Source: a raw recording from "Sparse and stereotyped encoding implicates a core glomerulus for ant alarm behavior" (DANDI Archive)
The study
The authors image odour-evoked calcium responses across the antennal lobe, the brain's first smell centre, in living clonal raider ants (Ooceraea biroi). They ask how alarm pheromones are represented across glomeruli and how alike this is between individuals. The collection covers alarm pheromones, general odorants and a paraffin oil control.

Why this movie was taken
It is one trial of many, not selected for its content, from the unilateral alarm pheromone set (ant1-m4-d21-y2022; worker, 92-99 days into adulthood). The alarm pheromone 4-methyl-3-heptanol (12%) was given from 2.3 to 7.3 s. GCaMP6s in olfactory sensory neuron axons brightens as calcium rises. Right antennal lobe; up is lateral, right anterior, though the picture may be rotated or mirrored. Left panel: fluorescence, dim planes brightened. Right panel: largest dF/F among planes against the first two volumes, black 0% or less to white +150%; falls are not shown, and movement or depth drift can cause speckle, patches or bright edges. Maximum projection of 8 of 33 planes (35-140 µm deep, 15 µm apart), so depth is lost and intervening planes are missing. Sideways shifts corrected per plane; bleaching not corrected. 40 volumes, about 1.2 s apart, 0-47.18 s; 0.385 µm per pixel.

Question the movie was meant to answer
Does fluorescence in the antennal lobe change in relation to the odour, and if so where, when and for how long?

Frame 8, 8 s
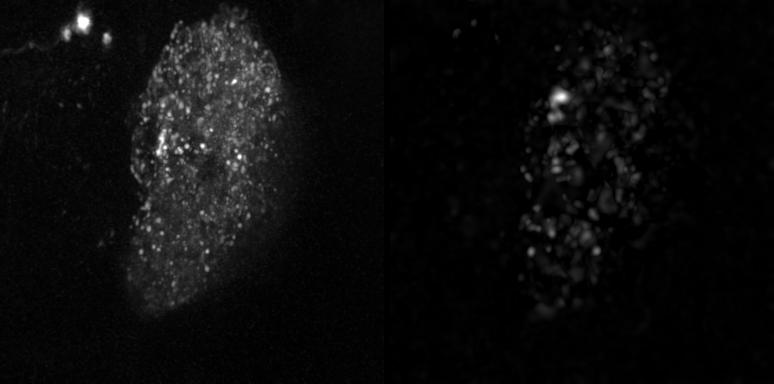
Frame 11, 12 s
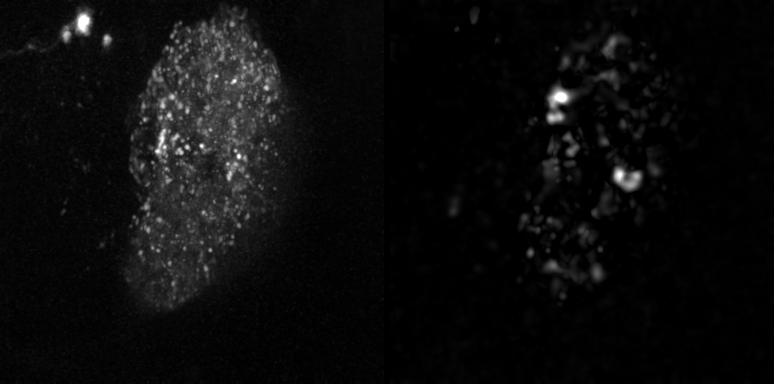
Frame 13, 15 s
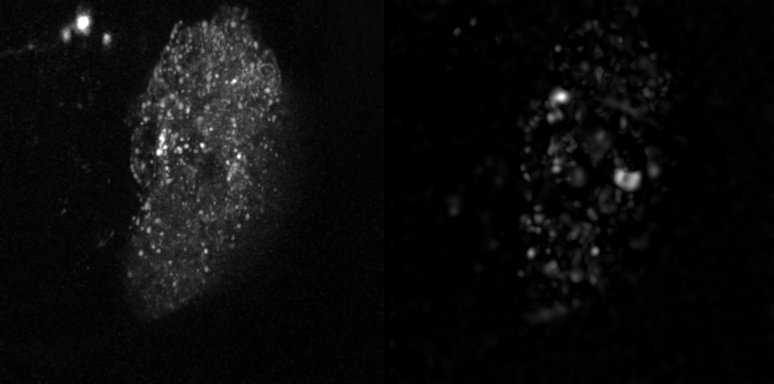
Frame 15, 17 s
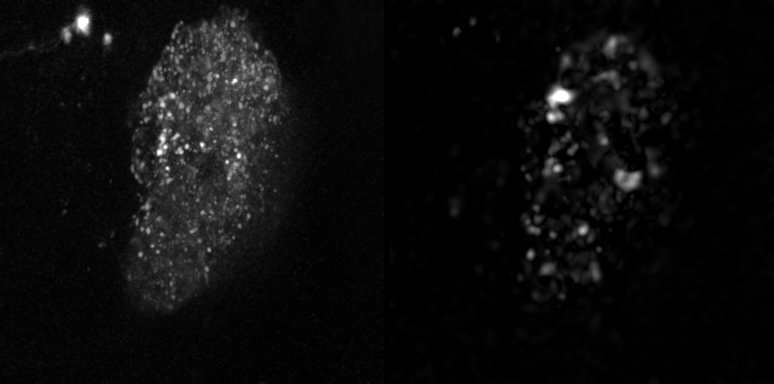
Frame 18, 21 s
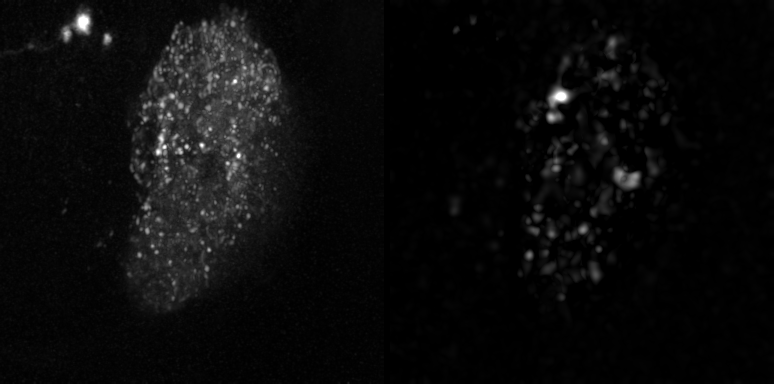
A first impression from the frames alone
A second site begins loading around odour offset and peaks about 6 s after it. Seen: no clear patch here at 6-7.3 s, a faint arm at 8.5 s, a growing crescent from 9.7 s, a peak at 13.3 s, a lower plateau, then a remnant by 30 s. It grows through volumes in which the posterior spot flickers, so movement alone is a poor cause. The earlier summary reports that a second trial repeats the order and the notched shape. Inference: this could be an off response, slow receptor recruitment, release from presynaptic inhibition, or a low-sensitivity receptor population. If repeatable, timing as well as location could carry information about the pheromone.

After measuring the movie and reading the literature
Late alarm-scent patch; off response untested
In one ant, a small notched patch in the brain's smell centre brightens from about 9-10 seconds and peaks at 13 seconds in two of two trials of one alarm scent but not in the one trial of another, and this is more likely a late ordinary response than a reaction to the scent ending, which these recordings cannot test.

Not tested, and not testable here: dependence on pulse length, odour arrival at the antenna, paraffin oil and GABA block. Whether the patch follows odour offset, and by what mechanism, therefore stays open.

Seen: a notched patch midway along the lobe, on its anterior side, stays near its early level through 7.3 s, is marginal at 8.5 s, clear at 9.7 s and peaks at 13.3 s at about 88% dF/F. In the fluorescence panel, 0 of 323 lobe disks brighten more over this window, and its changes do not follow lobe-wide speckle (r=0.10).

The dF/F panel repeats place, shape and peak volume in 1 of 1 further trial of the same pheromone in this ant. There the raw evidence is weak: +4%, with 16 of 229 disks rising more, and the slow plateau outlasts the first trial's decay. The patch is absent in 1 of 1 ketone trial (444 of 483 disks rise more). Two trials against one suggest odour selectivity in one ant, no more.

Late timing alone does not show an off response. In 1 isopropanol movie, 4 of 4 chosen sites peak at 7.3-14.5 s. In 2 of 2 other ants given the same pheromone a late local patch appears, in one of them beginning during the command; I picked these after seeing the maps and homology is unproven. The laboratory's follow-up paper takes frames 9-14 as the response peak, about 9.7-15.7 s at 1.2 s per volume, matching the crescent.

Measurements against my reading: the crescent lags the isopropanol sites by 4-5 s, so delivery alone may not suffice. An unbiased screen of the four 4-methyl-3-heptanol movies found 11 risers poorly coupled to speckle, only 4 with half-rise at 6-11 s and 7 at 15.7-43.6 s. Events unrelated to the pulse are common, which raises the chance of a spontaneous event to about 20%. I put an ordinary late response at 65%, an off response at 10%.

The posterior spot is an uncertain early reference because it follows lobe-wide speckle (0.82 and 0.89). Yet isopropanol sites couple too, so it may be a real response.

Both panels are projections of 8 of 33 planes, so a glomerulus shifting into a sampled plane cannot be fully excluded.

The nearest opened paper shows on, off and prolonged calcium responses in Drosophila sensory axons. What remains new is one late site in one ant, possibly the published alcohol-responsive glomerulus; the source paper could not be read.

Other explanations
(a) True off response or release from presynaptic inhibition, about 10%. For: rise just after nominal offset in 2 of 2 trials. Against: 1 of 2 other ants has late patches starting during the command, of unproven homology. Untested: pulse length, GABA block.
(b) Spontaneous event, about 20% (raised from 10% after). For: 7 of 11 low-coupled risers come at 15.7-43.6 s. Against: 2 of 2 same-ant trials peak in the same volume, 0 of 1 with the ketone.
(c) Depth movement or display, about 5%. Against: low coupling in 2 of 2 trials, largest raw rise of 323 disks in the main movie. For: weak raw rise in the second trial.
(d) Slow or low-sensitivity receptor population: not exclusive, a possible part of the best explanation; untested. The slow ketone site in the same ant is not good support: its coupling to lobe speckle is 0.53 and surround correlation falls to about 0.6.
(e) The posterior spot as an 'early' reference is uncertain: its flicker follows lobe-wide speckle (0.82 and 0.89 in volumes 8-20). But coupling is not a clean movement test: 3 of 4 isopropanol sites, with large responses, also couple at 0.56-0.69, so the spot may still be a real response.

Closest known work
Nearest opened: PMC5960692, Drosophila ORN axon calcium, on, off and prolonged classes (medians 25, 44, 27%) with PID-checked pulses of several lengths. Same: delayed and offset-following signals in sensory axons of glomeruli. Differs: fly, other odours, known odour offset.
PMC11265976 (opened): same species, sensor and pheromone; late peak window; PGa does not respond to 4-methyl-3-heptanone; one case of changed dynamics (3-hexanone in PGb declines more slowly in old ants). Differs: no crescent or off response in passages read.
PMC3499765 (opened): Drosophila IR neurons reach maximum later than OR neurons; electrophysiology, much shorter delays.
PMC13733831 (opened, abstract only): spontaneous OSN calcium events in pupae of this species; relevant to rival (b), but not adult.
PMC2841603 (abstract only): odour calcium imaging in Camponotus antennal lobe.
What is left as new: only the late course of one unidentified site in one ant.

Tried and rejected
Main-movie saturation and sideways or depth movement as sole cause. Cross-ant registration to prove homology: image correlation about 0.67, not used. Automatic half-rise times for the flickering posterior spot: unreliable. Coupling to lobe speckle as a pure movement test: not valid on its own, since real large responses also couple. My first version's firmer 'not supported' and 75%: lowered after a check.
Could processing make it? The panel takes the largest dF/F among 8 of 33 planes, on a two-volume baseline. That can create patches, hide falls and lose depth, and a glomerulus moving into a sampled plane could mimic a rise. In the main movie the rise survives in the left panel with a longer baseline, but both panels are projections; single planes were not available. In the second trial it survives only weakly.

